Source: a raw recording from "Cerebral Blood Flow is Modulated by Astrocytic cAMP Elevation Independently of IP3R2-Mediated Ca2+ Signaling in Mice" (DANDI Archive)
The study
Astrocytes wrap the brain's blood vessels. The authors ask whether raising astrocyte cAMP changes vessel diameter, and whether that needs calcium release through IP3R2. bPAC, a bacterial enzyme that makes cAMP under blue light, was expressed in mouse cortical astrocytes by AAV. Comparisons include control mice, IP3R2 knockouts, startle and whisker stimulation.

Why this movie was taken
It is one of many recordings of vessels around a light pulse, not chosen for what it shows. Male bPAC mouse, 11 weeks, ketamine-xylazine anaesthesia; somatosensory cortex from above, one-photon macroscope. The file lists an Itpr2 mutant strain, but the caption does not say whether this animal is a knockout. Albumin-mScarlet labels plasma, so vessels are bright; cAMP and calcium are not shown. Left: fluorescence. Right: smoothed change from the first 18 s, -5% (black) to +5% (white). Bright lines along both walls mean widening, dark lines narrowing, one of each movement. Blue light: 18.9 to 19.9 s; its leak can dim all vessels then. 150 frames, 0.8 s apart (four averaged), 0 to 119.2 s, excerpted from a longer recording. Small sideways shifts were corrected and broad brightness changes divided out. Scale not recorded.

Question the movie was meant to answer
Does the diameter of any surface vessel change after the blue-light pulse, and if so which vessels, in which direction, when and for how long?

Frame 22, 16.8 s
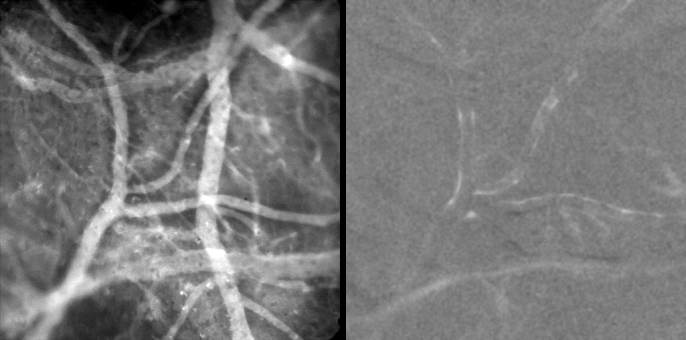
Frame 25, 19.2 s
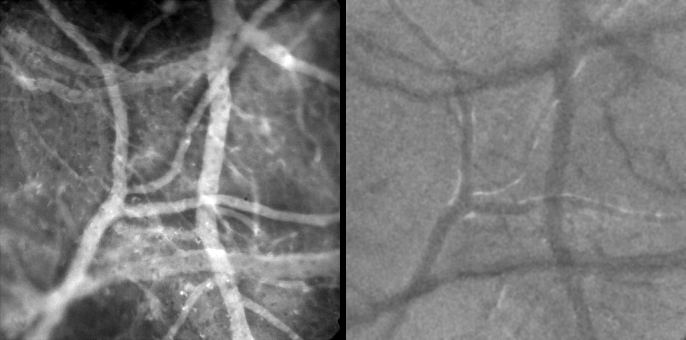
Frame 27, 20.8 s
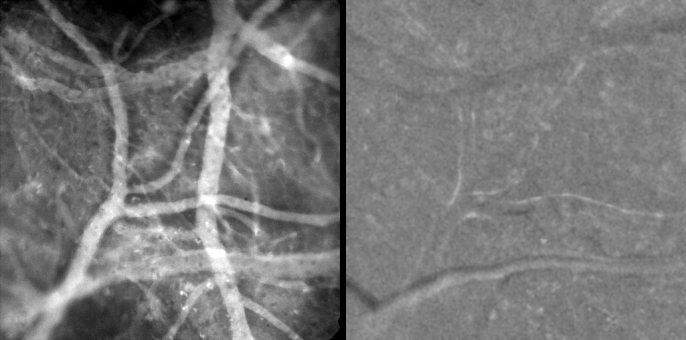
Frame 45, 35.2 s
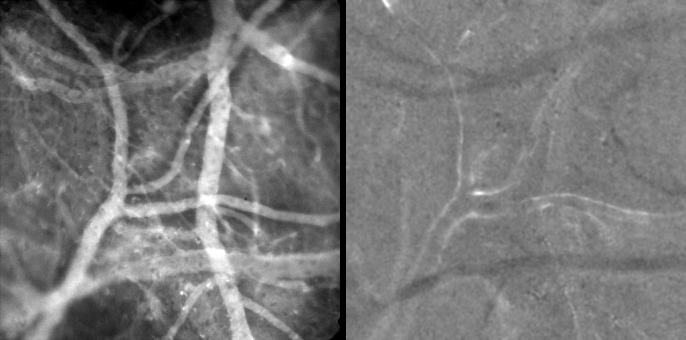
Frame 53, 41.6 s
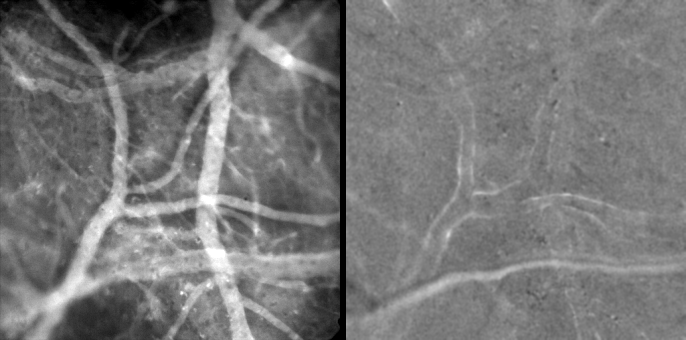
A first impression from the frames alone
The dilation after the light seems to start at the junction, while the one before the light appears first away from it. At 27.2 s the clearest edge signal is a small bright pair at the origin of the curved branch, while most of the network is flat. It is strongest there at 30.4 s, and by 33.6 to 36.8 s edges run along the curved branch, left trunk and cross-connecting branch. At 13.6 s, before the light, the first bright patches instead lie on the far curved branch, the upper left trunk and the outer cross-connecting branch, and the junction edge comes later. If real, a focal start followed by spread would suggest conducted relaxation from one site (inference), and would separate this episode from the earlier spontaneous one better than size or duration does. A dark spot beside the bright one means local displacement or a filling fine vessel could mimic the start.

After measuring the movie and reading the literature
Arteries widened patch by patch after light
After one light pulse this brain artery network first widened in a short patch at a fork, but the widening did not travel outward from the fork in order, and the same patch led another widening about 48 seconds after the pulse.

The tests that would settle this could not be run: there is one light trial in this field, no trial without light, and no count of patch starts across all movies. What follows rests on one post-light and one pre-light episode.

The observation stands. At 26 s the arteries are nearly flat; at 27.2 s a bright pair appears in the crotch between left trunk and curved branch. On the raw panel the curved branch at its origin goes from -1.6 to +17% in two frames, against noise of 2.4%, with both walls moving out; the trunk gains about 5 points, mostly at one wall. The dark neighbour was displaced seconds earlier. The pre-light episode starts far from the crotch.

The proposed spread is not supported. Windows near the crotch rise at a median 27.3 s against 32.5 s elsewhere, but 4 of 9 near windows are late, a few far ones are as early as the crotch, and onset does not order with distance (p=0.57). Nor does the start separate evoked from spontaneous dilation safely: the crotch leads again at 67-68 s, with the rest still narrow. That is 48 s after the pulse, so lingering cAMP remains possible, and the only truly pre-light episode did start elsewhere.

Patchiness recurs, with limits. Among four other bPAC movies, two show clear short-patch starts: 171, with two trunk patches of 3-4%, and 144, with a patch of 9% while the artery as a whole narrows. In 186, quiet beforehand, patches stand out near branches, but noise is 2.4% and 29% of the artery already exceeds 3% at 21.6 s. In 169 the widening is broad, before and after light. One patch in 144 predates the light. The control is blurred.

Could the processing have made it? Four-frame averaging blurs timing by under a second and cannot create a 5 s lag; the change panel is smoothed, but widths came from the left panel. The flat wide-field view cannot exclude local tilt or a filling microvessel. The excerpt leaves only 19 s before the light, too little to learn the vessels' own habits.

The favoured reading is that short stretches of artery wall relax at different times. Amplitudes correlate weakly between episodes (0.29, p=0.02), but onset order does not (0.02), so fixed hot spots are not shown. The muscle mechanism and the role of cAMP are untested, since only plasma is visible. Weakly coordinated segments in mouse pial arterioles are in print (PMC10942987); what is left as new is their appearance after an astrocyte cAMP pulse. The source paper was not accessible.

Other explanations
1. Conducted relaxation from the junction (about 12%). For: 5 of 9 near windows lead most others by about 5 s. Against: no distance gradient, 4 of 9 near windows late; separate starts in 171 and 144. A fast wave with late local filling would be missed at 0.8 s a frame.
2. Local movement, tilt out of focus, or a filling microvessel as the whole cause (about 13%). For: mostly one wall of each vessel moves, the cross-branch wall is already displaced, and this is a two-dimensional wide-field view. Against: both walls of the curved origin move out at f35-36.
3. Display, averaging or normalisation (about 3%). Against: measured on the left panel, local, and lasting many frames.
Separate question, timing: chance vasomotion rather than a light response, about 35% for this single episode. For: a similar dilation just before the pulse and later patches. Against: 171, 144, 186 and 169 also dilate between 20 and 37 s, and 186 was quiet before light.

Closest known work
Nearest opened: PMC10942987 (passages read). Mouse pial arterioles in vivo; correlation of radius changes falls with distance, and cooperated stretches span tens of micrometres (27.5-30 um in ME-Linker mice). Same: weakly coordinated short wall segments. Differs: spontaneous vasomotion and stroke, no astrocyte cAMP. Left as new: only that patchy starts are seen within seconds of an astrocyte cAMP pulse, in 3 of 5 bPAC movies.
PMC8270975 (passages read): dilation onset varies between cortical vascular arbours; sensory stimulus, between compartments.
PMC10487464 (passages read): albumin-mScarlet and astrocyte Gq, no diameter change.
Abstracts only: PMC6971292 (precapillary sphincters, not surface forks); PMC7481125 and PMC7935492 (propagating dilation); PMC5019460 (asks about intermittent localisation in retinal vessels).

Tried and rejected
Distance-onset gradient from the crotch: none. Fixed onset order across episodes: none, 38 windows. Far-first as the rule for every episode without a coincident pulse: fails for the crotch-led rise at 67-68 s, though that is post-light. Dark spot as partner of the bright one: it comes earlier. Branch points as the rule: not kept; patches in 171 lie along the trunk, and in 186 one side-vessel spot seen in the change panel at 20 s did not show as widening (+1.2 to 1.7%, SD 2.7%) until about 26 s. Vein crossings were left out because wall detection fails there. Speed in um/s: no scale.

